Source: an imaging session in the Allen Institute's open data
# At the top of layer 5, faint gratings outdo strong ones

A stronger image ought to produce a stronger message from visual cortex. In this mouse, the cells that carry that message did otherwise. Pyramidal neurons at the top of layer 5 were most active for gratings of 10–20% contrast. At 80% their average activity was no higher than on a blank screen. Cells that preferred faint gratings outnumbered cells that preferred strong ones by 28 to 11, although an earlier survey of the same mouse line found layer 5 almost entirely devoted to high contrast. Nine of the 28 belonged to a group that strong gratings actively turned down.

The mouse was unusual too, because it hardly ran. It sat for an hour and now and then shifted its feet. Those fidgets, typically advancing the wheel a few millimetres, changed the cells' average activity more than any change of contrast did.

## The cells and the experiment

Layer 5 is a main exit from primary visual cortex. Its pyramidal cells project to other cortical areas, the striatum, the thalamus and the midbrain, and each sends an apical trunk up towards the brain's surface. The Rbp4 line used here labels these projection classes together, so the targets of individual cells are unknown.

A female mouse, 89 days old, expressed the calcium indicator GCaMP6f in these neurons. Eight planes, stacked from 212 to 417 µm deep under one 400 µm square of cortex, were each imaged 9.5 times a second. The clearest cell bodies lay at 348 µm, and their place in layer 5 is inferred from the mouse line and the depth. The top plane mostly cut through trunks, and the deepest planes were too dim to yield much.

The mouse had no task. It watched gratings drift in eight directions, for two seconds each with one second of grey between them. Two blocks varied contrast from 5 to 80% at one cycle per second (1 Hz). Two others varied drift rate from 1 to 15 Hz at 80% contrast. Of 1,120 trials, 27 were blank, and six minutes of grey divided the session in half. Grating times agreed with a light sensor on the screen to within a millisecond.

Of 345 outlined structures, 156 gave at least ten clear calcium events. Many were one neuron seen at several depths, and counting each once leaves 92 active cells, some probably seen only as dendrites. Their clear events were rare, about one every two minutes in the median cell. Activity is given below in noise units: fluorescence above the cell's usual level, as a multiple of its frame-to-frame noise. Averages are small because they include many trials on which a cell did nothing.

## Activity peaks at 20% contrast

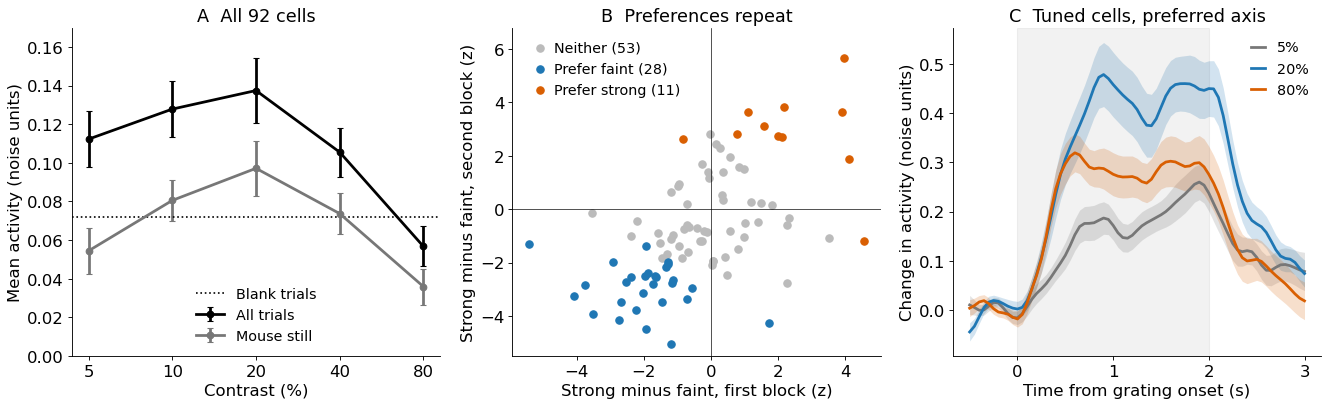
Mean activity rose from 0.11 units at 5% contrast to 0.14 at 20%, then fell to 0.06 at 80% (panel A; error bars and bands in the figures are standard errors). Blank trials gave 0.07. Twenty-eight cells (30%) were significantly more active for faint gratings, meaning 5–20%, than for 80%. Eleven (12%) showed the reverse. The margin narrows to 18 against 12 if 5–10% is compared with 40–80%.

These preferences lasted (panel B). All 17 cells that favoured faint gratings in the first contrast block leaned the same way in the second, half an hour later. The decline also reached the stimuli that cells liked best. Sixty-one cells were tuned to direction. At their preferred direction, identified from separate trials, they averaged 0.56 units at 20% contrast and 0.36 at 80%, and 41 of them declined. Their small responses to off-axis directions disappeared altogether, from 0.07 to zero.

Movement did not create the peak. When the mouse had been still for at least ten seconds, activity was still 0.10 at 20% and 0.04 at 80%, though fewer cells reached significance (14 faint, 8 strong). Nor did the glow of the surrounding tissue create it: the counts were 28 and 12 with that background left in. None of 89 nearly silent structures showed a preference.

Millman and colleagues (eLife, 2020) used the same mouse line and the same bar width and speed. They found low-contrast pyramidal cells in layers 2/3 and 4, but almost none in layer 5, which they imaged at 375 µm. Depth does not obviously explain the disagreement. Here faint-preferring cells outnumbered strong-preferring ones by 13 to 2 at 295–317 µm and by only 12 to 9 at 348 µm, but that trend is not secure (p = 0.08). Average activity still halved between 20% and 80% contrast at 348 µm, and it fell at least as steeply in the few cells at 368 µm. The earlier study classified cells differently, which may account for some of the difference.

## Strong gratings start fast and then stall

The response to a strong grating began normally (panel C above). For motion along their preferred axis, tuned cells reached half their peak in 0.60 s at 5% contrast, 0.45 s at 20% and 0.35 s at 80%, where the peak was lower than at 20%. Early on, 0.15–0.45 s after onset, the responses to 20% and 80% were about equal, at 0.15 and 0.16 units. Then the 80% response stopped growing. During the final second it averaged 0.29, against 0.43 for the fainter grating. The early values are noisy, so the evidence that suppression arrives late is modest (p ≈ 0.04).

Cells also had their own pace. Among 13 strong responders, the time to half peak ranged from 0.2 to 1.15 s, and their order held between the two halves of the session (rank correlation 0.74). These times include the lag of the indicator and may reflect when a bar reaches each receptive field. They do not show one cell driving the next. Drift rate mattered little from 1 to 8 Hz, where responses stayed between 0.38 and 0.51 units, but 15 Hz roughly halved them.

A normal start followed by a stall suggests that excitation arrives intact and is then overtaken by inhibition. Somatostatin interneurons are a plausible source. In the Millman study they preferred high contrast and were only weakly selective for direction, while the VIP interneurons that inhibit them preferred low contrast. The balance shifted near 20%, just where activity turns down here. No interneurons were recorded in this session, and adaptation of the incoming excitation could give a similar time course.

## Horizontal motion is reported best, whether faint or strong

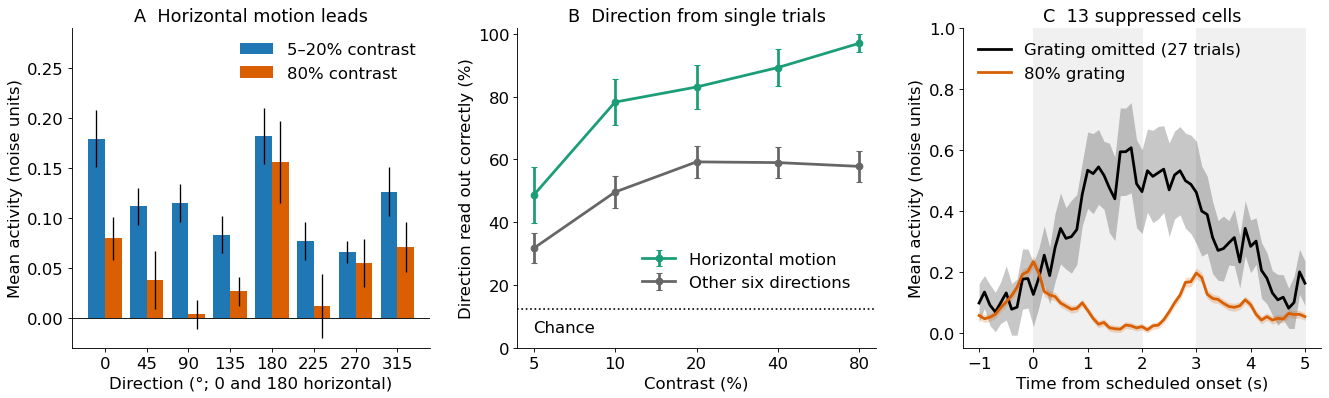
Tuning was narrow. A step of 45° from the preferred direction cut the average response from 0.40 to 0.05 units, while the opposite direction kept 0.24. The cells therefore cared more about the axis of motion than about its sign.

The axes were very unequally served (panel A). Faint vertical bars moving horizontally drove the population to 0.18 units, against 0.10 for the other six directions. At 80% contrast the gap was as wide, 0.12 against 0.03. Of 29 cells tuned at faint contrasts, 21 (72%) preferred horizontal motion, where an even spread would give 25%. They split almost equally between the two horizontal directions, ten and eleven. The share was lower when only still trials were counted, 12 of 21, and among cells tuned to slow, strong gratings, 19 of 42. But when the same tuned cells were followed across contrasts, it hardly changed: 52% preferred horizontal motion for faint gratings and 48% for strong ones.

The population identified which of eight directions was shown on 40% of held-out trials at just 5% contrast, against a chance level of 12.5%. Accuracy reached 65% at 20% contrast and stayed at 67% for both 40% and 80%. So the loss of activity at high contrast cost no measurable accuracy, presumably because untuned activity was removed along with some of the tuned response. Horizontal motion led throughout (panel B). It was identified on 70% of faint trials, against 47% for the other directions, and on 97% of strong trials, against 58%.

Millman and colleagues described a bias towards front-to-back motion at low contrast in layer 2/3, with no directional bias in deeper layers. The bias here is of a different kind, favouring an axis and persisting at high contrast. It could be inherited from inputs that are especially sensitive to horizontal motion. One patch of cortex cannot show whether it holds across the visual field.

## A minority of cells works in the gaps

Thirteen cells (14%) were turned down by strong gratings (panel C above). Their activity climbed during each second of grey to 0.19 units, then sank to 0.02 late in the next grating. All eight directions and all five drift rates suppressed the group. Nine of the 13 were among the faint-preferring cells, so that group includes cells that chiefly prefer an empty screen. Without them, faint-preferring cells lead by only 19 to 11.

The fall was more than calcium fading from an earlier response. When a grating was omitted, these cells kept climbing to a mean of 0.56 units and came down when the next grating appeared. One cell supplied about 40% of that mean, and the median cell reached 0.27. Eight cells identified from the drift-rate blocks alone were all suppressed again in the contrast blocks. Suppression deepened step by step with contrast, and a 5% grating could not be told from a blank in the same blocks. The number 13 depends on the definition: only five cells passed a stricter individual comparison with the few blank trials.

During the six minutes of grey, the 13 cells supplied 53% of the population's summed activity, with one cell providing about a third of their share. Much of it came in one 50-second spell around a run of fidgets, outside which the group supplied about a third of the total. These cells explain why a strong grating and a blank screen gave similar averages. The other 79 cells rose from 0.01 units on blanks to 0.07 at 80% contrast, while this group fell silent. Those 79 still peaked at 20% contrast, with 0.13 units.

The simplest mechanism is excitation that waxes and wanes with the animal's state, held down by untuned, visually driven inhibition. The rise on blank trials need not signal surprise, because it continues a climb that begins in ordinary gaps.

## A fidget nearly doubles the tuned response

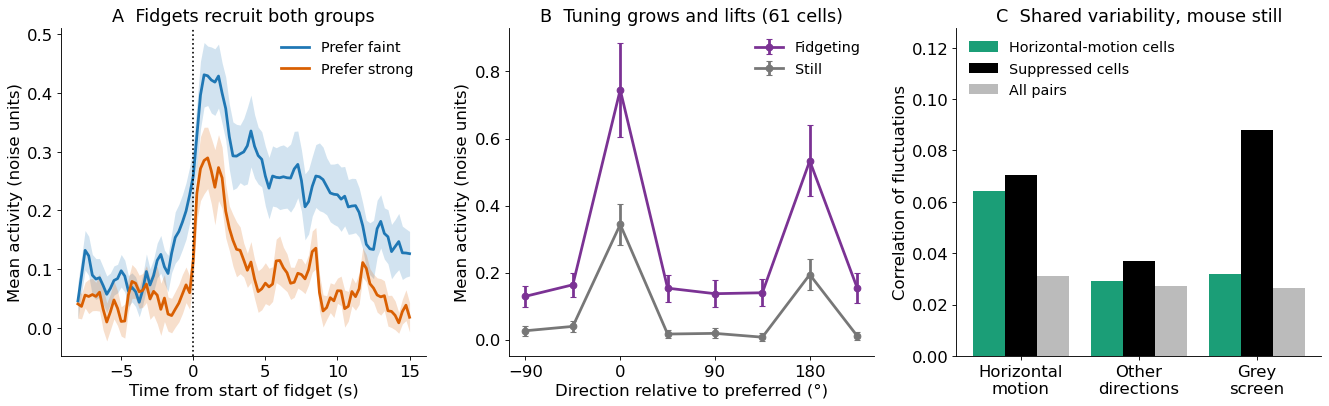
The wheel moved for only 4% of the session, in 62 bouts. The median bout lasted 2.3 s and produced a net displacement of 3 mm. Yet mean activity rose from 0.06 to 0.27 units within two seconds of a bout's start, and it rose in 45 of the 46 bouts that followed a quiet spell. Even twitches shorter than a second raised it from about 0.05 to 0.17. Fifty-two cells were significantly more active on trials with movement, and two were less active.

Fidgets both lifted and stretched the tuning curves (panel B). Responses to the preferred direction grew from 0.34 to 0.75 units, and responses at right angles to it from about 0.02 to 0.14. The difference between the two grew 1.8-fold, where chance alignments of movement and trials gave 0.8 to 1.3. The factor was 1.7 without the nine bouts that travelled more than 2 cm. It varied from 1.2 to 2.5 across the four blocks.

Movement of the brain under the microscope is an unlikely explanation. The increase was largest for each cell's own preferred direction, and nearly silent structures brightened by only 0.02 units, against 0.19 for active cells. Larger responses did not bring a clearly better message, however. Direction was identified on 63% of trials with movement and 59% of still trials.

The two contrast groups followed different time courses (panel A). Five to ten seconds after a bout began, strong-preferring cells were nearly back at baseline. Faint-preferring cells were still at 0.25 units, against 0.08 beforehand. Some of that tail reflects continuing movement, and some may reflect slower calcium clearance.

Running is known to enlarge visual responses in mouse cortex. Here enlargement needed almost no travel, which points to the arousal that accompanies movement. Noradrenergic and cholinergic axons in cortex track brief arousals even in quiet mice (Reimer and colleagues, Nature Communications, 2016). If such arousal releases pyramidal cells from somatostatin inhibition, fidgets and high contrast could be pushing one circuit in opposite directions. That is a guess, and no eye measurements were available to test it or to exclude shifts of gaze and eyelid.

## Two loose groups share fluctuations at different times

While the mouse was still, cells varied almost independently from trial to trial. With each stimulus's average effect removed, the mean correlation between pairs was 0.028. It was about the same for cells 40–100 µm apart as for cells more than 200 µm apart. The strongest shared pattern accounted for only 5% of the variance. Including fidgets raised the mean correlation to 0.040.

Two groups stood above this background (panel C above). The 28 cells that preferred horizontal motion across the whole session fluctuated together while it was on the screen, at 0.064 against 0.031 for all pairs. During other directions (0.029) or prolonged grey (0.032) they were little more coupled than randomly chosen cells. They gave no clear sign of reactivating as a group without their stimulus.

The suppressed cells were coupled on grey, at 0.088 against 0.027 for all pairs. They were more weakly coupled during horizontal motion, and not clearly during other directions. The two groups had just one cell in common.

Common input that becomes visible when cells are near firing threshold would account for most of this. Tightly connected assemblies are not required. Imaging noise lowers all these values, and it hides correlations most effectively when cells are quiet.

## Trunks carry a dim, brief echo of the cell body

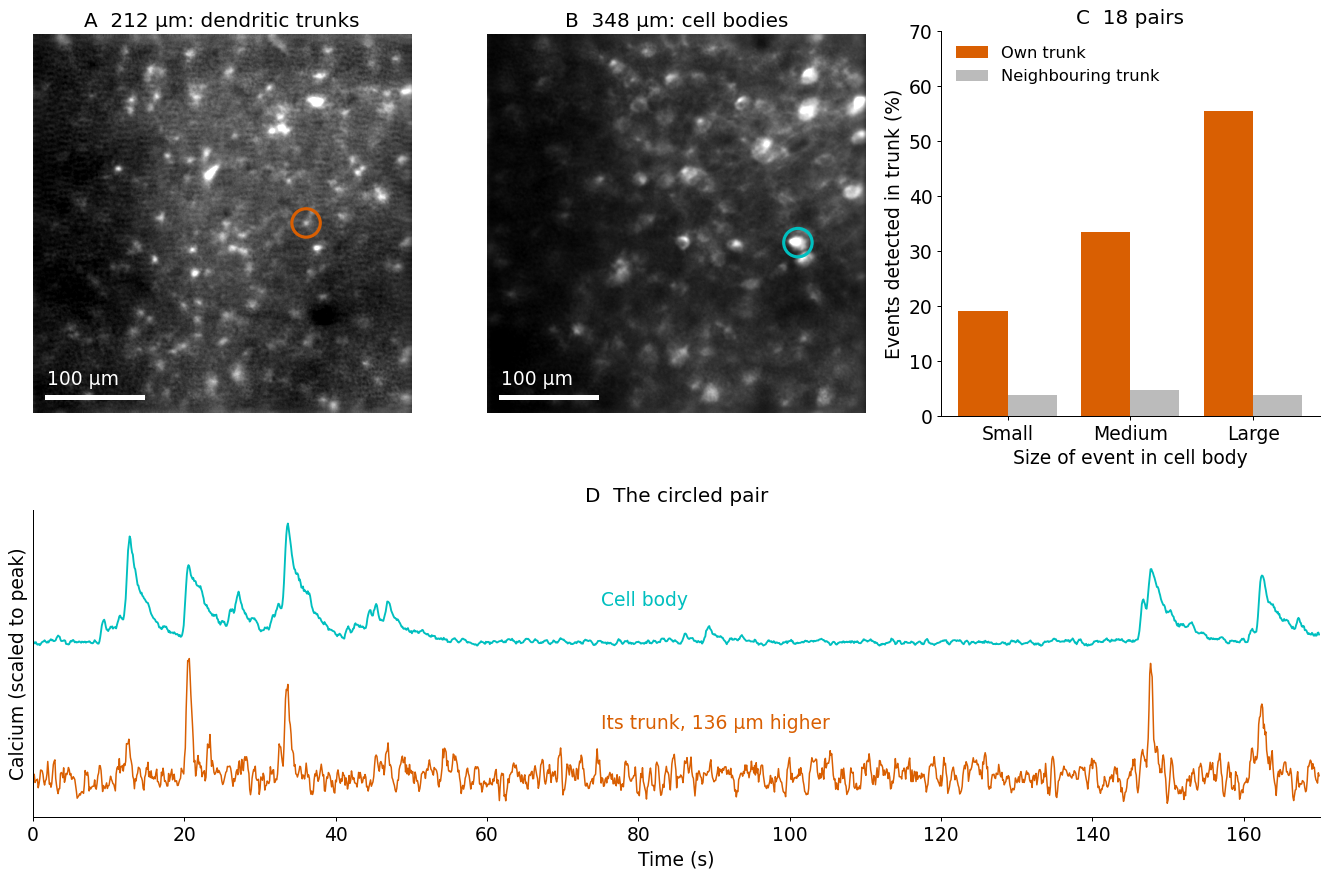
The stacked planes caught some neurons twice over, as a cell body and as a trunk 136 µm higher (panels A and B). Partners were offset along a consistent tilt of about 15°, as expected of parallel dendrites crossing the planes obliquely. Eighteen of the 44 active cell bodies at 348 µm had a likely trunk in the first half of the session. Seventeen of those pairings held in the second half, which supplied the following numbers.

Of 160 clear trunk events, 132 coincided with activity in the cell body, where chance would give about 6%. In the other direction, only 36% of 556 cell-body events were detectable in the trunk. The share rose from 19% for the smallest third of events to 55% for the largest (panel C). A neighbouring trunk registered about 4% regardless of size. Fidgeting made no evident difference, with 37% detected during movement and 36% outside it. Trunk events were also briefer, lacking the cell body's long tail (panel D).

The rise with size does not mean that only large events climb the dendrite. Relative to its noise, the trunk's average signal was about a quarter of the cell body's for small, medium and large events alike. A faithful copy that dim would be detected for about 17% of the smallest events and 65% of the largest, close to what was seen.

Francioni and colleagues (eLife, 2019) found that layer 5 calcium events become rarer with distance from the cell body, and that in slices rapid bursts of spikes carry them up the dendrite more effectively than slow firing does. Some events may fail here too, since about a quarter of those that should have stood clear of the noise were missing. But dimness explains most of the asymmetry. The session offers little evidence that trunks at this height act independently of their cell bodies.

## What this patch of cortex sends out

In this one mouse, the amount of upper layer 5 activity was a poor guide to stimulus strength. Contrast changed which cells were active: a suppressed minority on grey, broad activity for faint gratings, and weaker but equally informative responses for strong ones. Horizontal motion was favoured throughout. The animal's small movements had a larger effect on the overall level. Whether the faint-preferring cells form a distinct projection class, and whether somatostatin inhibition is what silences them, would need recordings from identified cells in more animals.

